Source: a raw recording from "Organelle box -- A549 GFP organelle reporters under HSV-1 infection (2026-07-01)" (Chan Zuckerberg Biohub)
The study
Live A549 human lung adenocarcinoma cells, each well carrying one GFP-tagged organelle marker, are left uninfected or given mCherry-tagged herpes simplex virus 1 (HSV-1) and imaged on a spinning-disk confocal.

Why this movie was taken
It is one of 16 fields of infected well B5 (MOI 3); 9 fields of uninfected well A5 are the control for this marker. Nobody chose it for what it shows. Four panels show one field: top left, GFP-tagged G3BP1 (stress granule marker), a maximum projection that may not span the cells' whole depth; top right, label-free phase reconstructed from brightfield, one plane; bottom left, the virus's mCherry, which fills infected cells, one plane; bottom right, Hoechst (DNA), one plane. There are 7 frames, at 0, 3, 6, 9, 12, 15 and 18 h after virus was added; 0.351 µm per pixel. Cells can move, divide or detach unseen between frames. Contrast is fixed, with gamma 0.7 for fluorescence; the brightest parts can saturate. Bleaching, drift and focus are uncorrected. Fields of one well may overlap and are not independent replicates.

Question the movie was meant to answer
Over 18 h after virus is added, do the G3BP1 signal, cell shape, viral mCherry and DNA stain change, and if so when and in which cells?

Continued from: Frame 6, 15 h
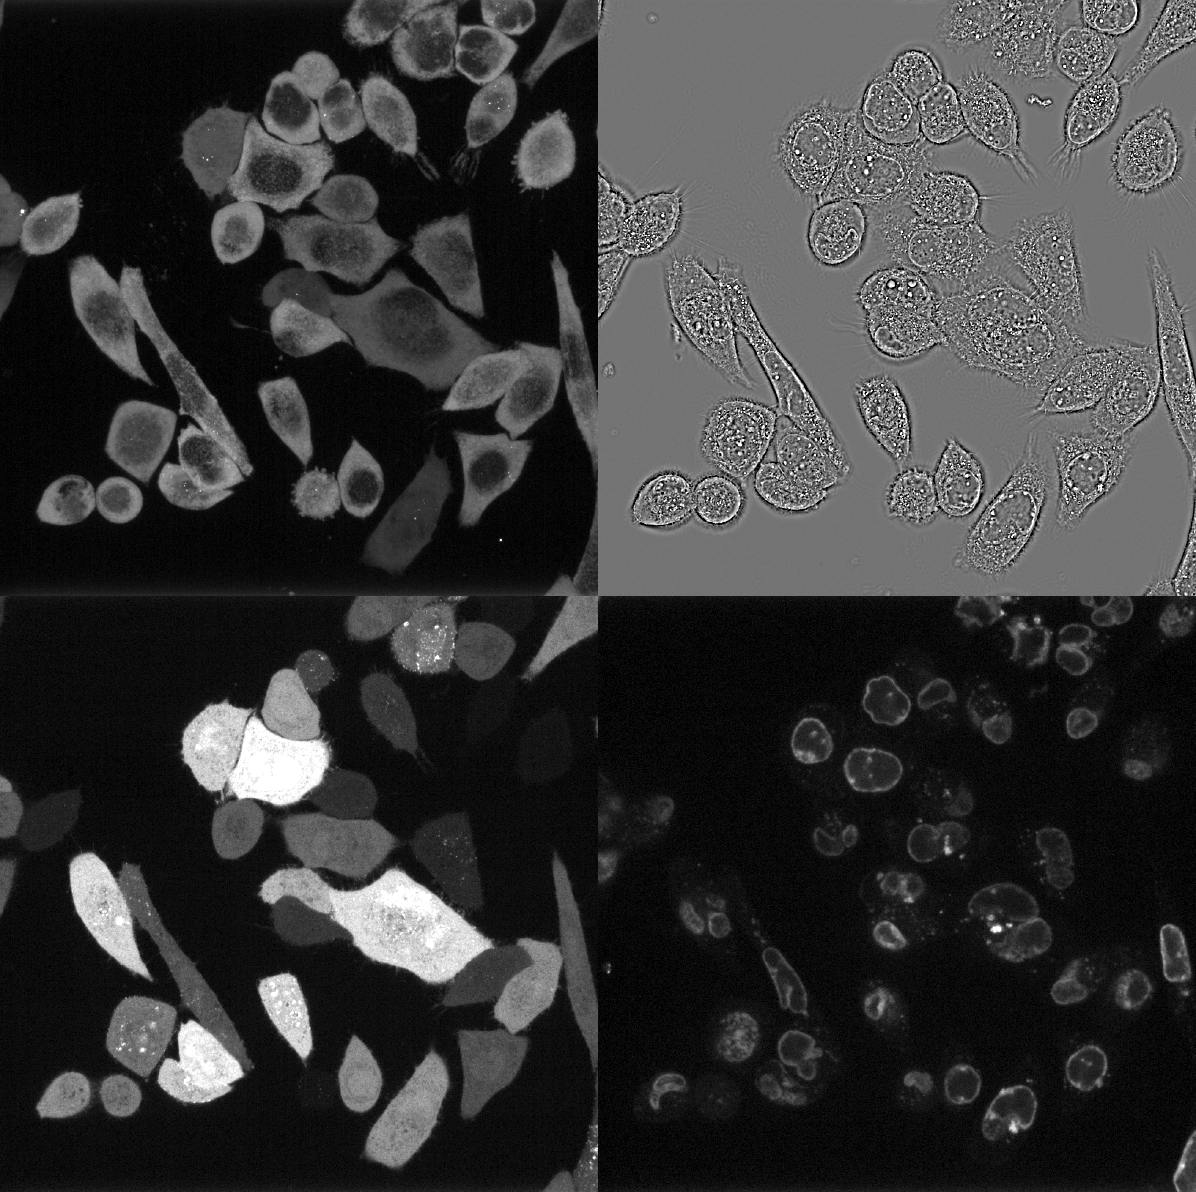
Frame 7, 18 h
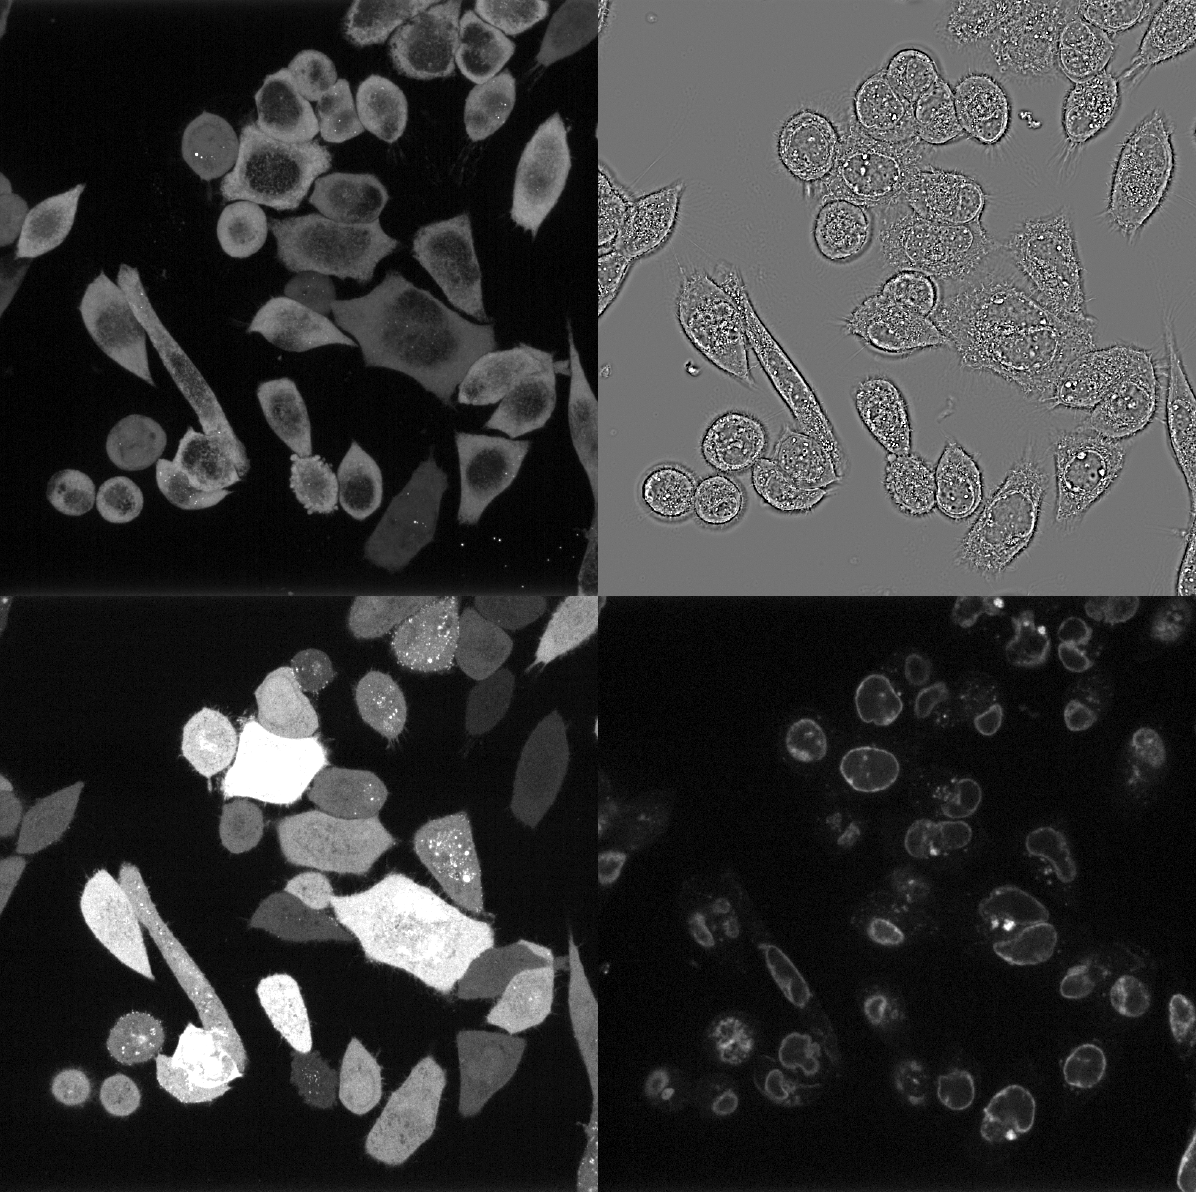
The virus has now reached expression in essentially every cell in view, as late starters catch up. mCherry is clear in the upper-right and right cells, and the small spiky lower cell, barely above background at 15 h, is now plainly positive. Since such spiky or earlier punctate cells keep turning positive, infection below detection looks likelier than pure bystander stress, though secondary spread remains possible. The right-central cell, which held G3BP1 puncta at 6–9 h, brightens strongly in mCherry, and its lobed nucleus becomes a smooth hollow rim, consistent with merging replication compartments. Its mCherry bodies, already present at 15 h, are brighter and may be lysosomes or aggregates.

The broad lower-left cell rounds, dims in G3BP1-GFP and loses its dark nuclear outline, while keeping moderate mCherry and mottled chromatin rather than a hollow nucleus. G3BP1 change is therefore not confined to the most advanced cells. The half-moon cell, already even in G3BP1, also rounds, whereas its brightest neighbour stays spread and keeps a dark nucleus within G3BP1-rich cytoplasm. Loss of the nuclear outline may therefore accompany failing adhesion, but the lower-right cell remains spread without an outline, so rounding is not required. An elongated cell at the upper-right edge also loses about a third of its cytoplasmic G3BP1 while its nuclear signal holds. The right cell has elongated. No stress granule wave returns.

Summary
HSV-1 turns the nuclei of these A549 cells into sites of viral replication, and the cells enter expression at different times. At 0 h they form a flat, joined island with diffuse cytoplasmic G3BP1 and no viral mCherry. By 3 h many edge cells have contracted or rounded before any mCherry is detectable, and by 6 h the island has come apart. Cells cover 59% of the field at 0 h and 37% at 18 h, while three uninfected fields fill in, by division as well as spreading. By 6 h about six cells are clearly positive, and some have dark pockets inside their nuclei with Hoechst-stained chromatin pushed to the rim, as replication compartments do in other work (PMC5378911). Between 9 and 15 h mCherry rises steeply, late starters join, and several partitioned nuclei become single hollows, probably as compartments merge. By 18 h essentially every cell in view is positive.

G3BP1 forms puncta in a minority of mCherry-negative cells at 6–9 h, and these largely fade by 12 h. No widespread stress granule response follows, consistent with viral restraint of PKR signalling, which was not measured here. From 15 h a few positive cells dim in G3BP1-GFP and stop excluding it from the nucleus.

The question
Largely answered. All four readouts change. Viral mCherry appears by 6 h and reaches nearly all cells by 18 h. Hoechst-stained chromatin moves to the rim in positive cells from 6 h, spreading through 18 h. These two changes are clear, and neither occurs in the uninfected fields. Cell shape changes by 3 h at the island's edges and by 6 h across it; uninfected cells stay spread, so the contraction belongs to the infected well, though it precedes visible mCherry and inoculum effects are not excluded. Some cells later re-spread, so rounding does not track viral load. G3BP1 puncta appear in a few mCherry-negative cells at 6–9 h; uninfected cells show only sparse specks. Typical G3BP1 intensity falls by about 35% over 18 h, against 0–16% in uninfected fields, and typical Hoechst intensity by nearly 60%, against roughly 20–40%. Bleaching, focus and cell shape may account for part of this, not all. Only one uninfected well was available.

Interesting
1. Several cells with G3BP1 puncta at 6–9 h turn mCherry-positive only at 12–18 h. A stress response may delay viral expression, or these cells may simply have been infected later. Two other fields of this well also show puncta, mostly in mCherry-negative cells but later in some positive ones, so exclusion is not absolute. Confidence is low to moderate: cells are few and identities uncertain across 3 h gaps. Test with frequent imaging, PKR or G3BP1/2 knockout, and a block on secondary spread.

2. The half-moon, lower-right, small and lower-left cells all dim in cytoplasmic G3BP1-GFP and lose the dark nuclear outline, yet keep mCherry. In the first three the nuclear signal rises as the cytoplasmic signal falls, which suggests nuclear entry through a failing envelope, with some protein turnover as well. Rounding could hide the outline in a projection, but the lower-right cell stays spread. Test with z-stacks, a nuclear-envelope marker, G3BP1 blots, proteasome inhibition and a vhs-null virus.

3. Two central neighbours become one apparent cell with two nuclei by 9 h. Only one carried faint mCherry at 6 h, yet mCherry then fills the whole cell evenly with no boundary between them. Glycoprotein-driven fusion is likely but unproven; uninfected fields also hold multinucleate cells. Test by mixing differently labelled cells, a membrane dye and gB-null virus.

